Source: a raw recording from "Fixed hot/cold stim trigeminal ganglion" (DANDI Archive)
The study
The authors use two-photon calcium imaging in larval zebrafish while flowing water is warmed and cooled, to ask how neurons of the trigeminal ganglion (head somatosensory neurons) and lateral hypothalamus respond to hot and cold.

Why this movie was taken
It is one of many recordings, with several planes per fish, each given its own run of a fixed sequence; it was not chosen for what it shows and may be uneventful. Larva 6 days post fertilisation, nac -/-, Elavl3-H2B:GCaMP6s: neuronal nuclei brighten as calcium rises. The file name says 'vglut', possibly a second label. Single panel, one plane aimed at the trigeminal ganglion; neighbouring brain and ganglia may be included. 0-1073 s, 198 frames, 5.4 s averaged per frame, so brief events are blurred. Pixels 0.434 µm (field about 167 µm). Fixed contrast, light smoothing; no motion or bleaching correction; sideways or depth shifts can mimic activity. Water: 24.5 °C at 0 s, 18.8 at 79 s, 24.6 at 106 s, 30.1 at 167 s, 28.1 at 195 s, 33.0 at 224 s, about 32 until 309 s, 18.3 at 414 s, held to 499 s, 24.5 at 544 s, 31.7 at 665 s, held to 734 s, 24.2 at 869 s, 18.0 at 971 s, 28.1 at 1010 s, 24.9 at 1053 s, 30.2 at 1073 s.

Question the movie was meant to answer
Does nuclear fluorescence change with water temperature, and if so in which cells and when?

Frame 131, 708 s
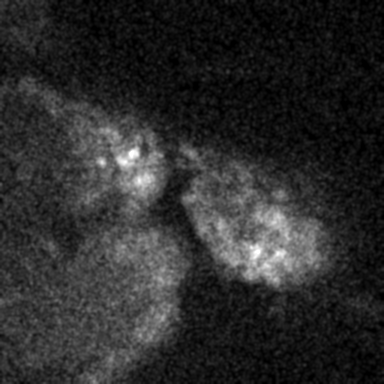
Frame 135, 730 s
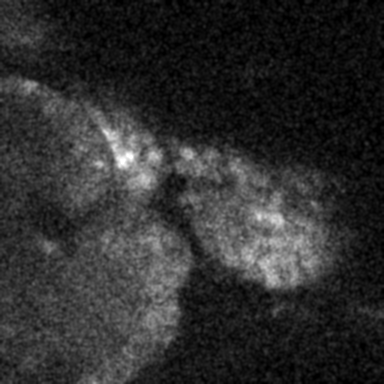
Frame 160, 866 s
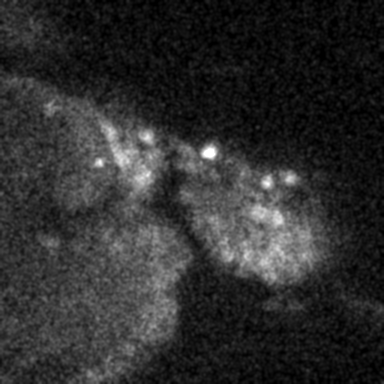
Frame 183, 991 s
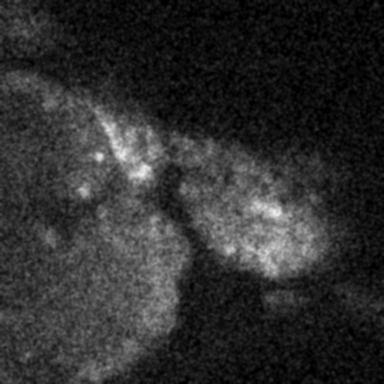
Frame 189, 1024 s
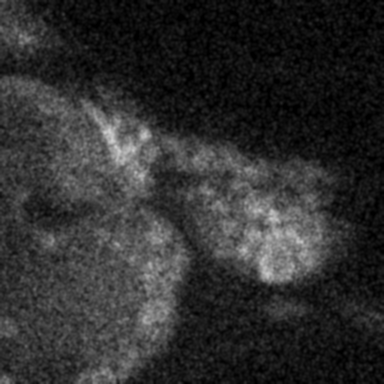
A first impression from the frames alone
Cold signals pass from cell to cell during slow cooling, and each cell switches off as the next switches on. Seen: the forward-pole neuron dominates at 844-888 s (about 25 to 22 °C) and is faint by 910 s. The inner pair then takes over at 910-926 s, and the brain-margin neuron is bright at 931-970 s. The inner pair and brain neuron occupy the same places, to about 1 µm, in the 309-499 s cooling. Known: simple cold detectors with staggered thresholds would add cells as it gets colder, not replace them, and chemical synapses between ganglion somata are not generally expected. Inference: each neuron may be band-pass, through intrinsic adaptation, channel inactivation or depolarisation block, so a few cells divide the cool range. Slow depth drift could imitate part of the hand-off.

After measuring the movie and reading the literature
A cool-sensing neuron reads temperature history too
In one zebrafish larva, a neuron at the edge of the head's sensory ganglion lit up in mildly cool water and went dark as it got colder in all six such coolings over three recordings, but it stayed dark when the same mild temperatures were reached from colder water, so temperature alone does not set its activity.

What is missing comes first. No ramps of different speed over the same range, no volumetric imaging and no second fish with this cell were available, so rate, dwell time and starting temperature cannot be separated. The test for exclusion between the edge cell and its neighbour was negative.

The first reader saw activity move from a neuron at the ganglion's forward edge to two neighbours and then to a brain-margin cell. The first step is real: the edge cell fades at 893-920 s as the inner pair rises at 899-915 s, and they are separate nuclei. The tidy relay is not: the inner pair and brain cell overlap widely, their order varies, and the edge cell flickers back at 18 °C.

Over three separate runs of this fish, the edge cell is on in mild cool water and off in deeper cold in 6 of 6 first and third coolings. Could drift do this? Matching frames by tissue depth within each run, the cell is off in 12 of 12 matched cold frames in two runs; the third run has none to test.

Temperature alone does not set it. When 24-25 °C is reached from cold, it is on in 0 of 38 matched frames (planes 2 and 4). It is also silent in the rapid second cooling in 3 of 3 runs, but only 6 of 18 frames are matched, so drift could explain part of that. Against a simple rate rule, it stays on during the first part of the fast stage of the third cooling.

Inner cell 2 stops firing while water is held near 18 °C: 36 of 36 frames off, 30 matched. That is adaptation. The same is not shown for the brain cell.

Nothing supports signals passing between the cells. In plane 2 the edge cell switches off while the inner pair stays silent, mostly at depths where that pair can be seen.

My reading, inferred, is independent cells that differ in threshold, adaptation and history dependence. Other mild-cool cells nearby behave differently, so I claim one cell, not a class. Cold afferents that fade in deeper cold are known in mice, and silence on warming is a known property of cold endings. I found no zebrafish report, with limited coverage.

Could processing make it? Averaging 5.4 s blurs onsets, so gaps of one or two frames are not trusted; display clipping flattens peaks and hides their true size; smoothing mixes close neighbours slightly. None makes one nucleus dark and another bright for tens of seconds. The movie is the whole recording of a single plane, not an excerpt or projection, so cells above or below are unseen. Fish 48 and 59 gave no clear repeat.

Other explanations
1. Fixed band-pass cells (first reader's inference). For: pole cell on at about 25-22 °C and off below about 21 °C in 6 of 6 coolings. Against: 0 of 38 matched frames on at 24-25 °C from cold; inner 2 stops at constant 18 °C; wide overlap. A band-pass cell with slow build-up and a cooling direction requirement is NOT excluded and is close to my reading. Strict form about 10%.
2. Depth drift. Shown to exist. For: some silences are unmatched, most of all cooling 2 (12 of 18) and plane 2's cold phase (0 of 6 matched). Against: 12 of 12 matched off frames in planes 3 and 4. It may set amplitudes and could explain cooling 2. As main cause of the cooling-3 switch about 7%.
3. Signal passing or inhibition between these cells. For: timing at 893-910 s. Against: pole falls before inner 2 rises in cooling 1 in 3 of 3 runs; switches off without the inner pair in plane 2; overlap at chance level. Unseen cells could still act. About 5%.
4. Depolarisation block or channel inactivation in cold. For: fall as temperature drops. Against: brief pole firing at 18.2 °C. Calcium cannot settle it. About 15%.

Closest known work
Nearest: PMC5392520 (opened at passages). Mouse skin afferents; one class (high-threshold mechano-cold C-fibres) fires most to cooling and reduces 'responsiveness in the cold range'. Same: an afferent that fades in deeper cold. Differs: mouse, single-unit recordings. Left as new: the case in a larval zebrafish ganglion-margin cell, and its silence at the same mild temperatures when reached from cold.
PMC4591370 (opened at passages): cold endings show dynamic and static responses, silencing on warming, and adaptation; this already predicts silence during warming and part of the history effect. Differs: mouse cornea and model.
PMC5492152 (opened at passages): staggered thresholds and adaptation in mouse cold fibres; most cold-specific fibres persist below 10 °C, one was silenced at 18 °C.
PMC4843090 (opened): insect thermosensation review, general relevance.
PMC10624821 (search abstract only): fly ON transients tracking temperature change.

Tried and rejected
My first depth test pooled planes and gave a wide range (-0.097 to +0.054); the within-run test is stricter and narrowed the cooling-2 claim. My first statement that the brain-margin cell fades at held 18 °C is withdrawn: it is off in 7 of 8, 2 of 8 and 0 of 8 hold frames in cooling 2 (none depth-matched) and 0 of 4 in each run in cooling 3. Inner 1 is mixed (off frames matched in plane 4, in plane 2 cooling 3 and 1 in plane 3; 0 matched in planes 2 and 3 cooling 2).
Other mild-cool cells do not follow the pole cell: rim cell (289,178) stays on to 82 s and 19.4 °C in cooling 1 (planes 2, 3) and is on in 12 of 16 hold frames at 544-629 s in plane 2; brain cell (149,138) is on at 18 °C in cooling 2. So no class is claimed.
Tissue PCA depth measure mixed with temperature. Mutual-exclusion test negative. Automatic class counts mix warm cells and drift, not used. Fish 59 candidates are irregular bursts. The position labelled inner 1 in plane 4 also fires in warm water and may be another cell.

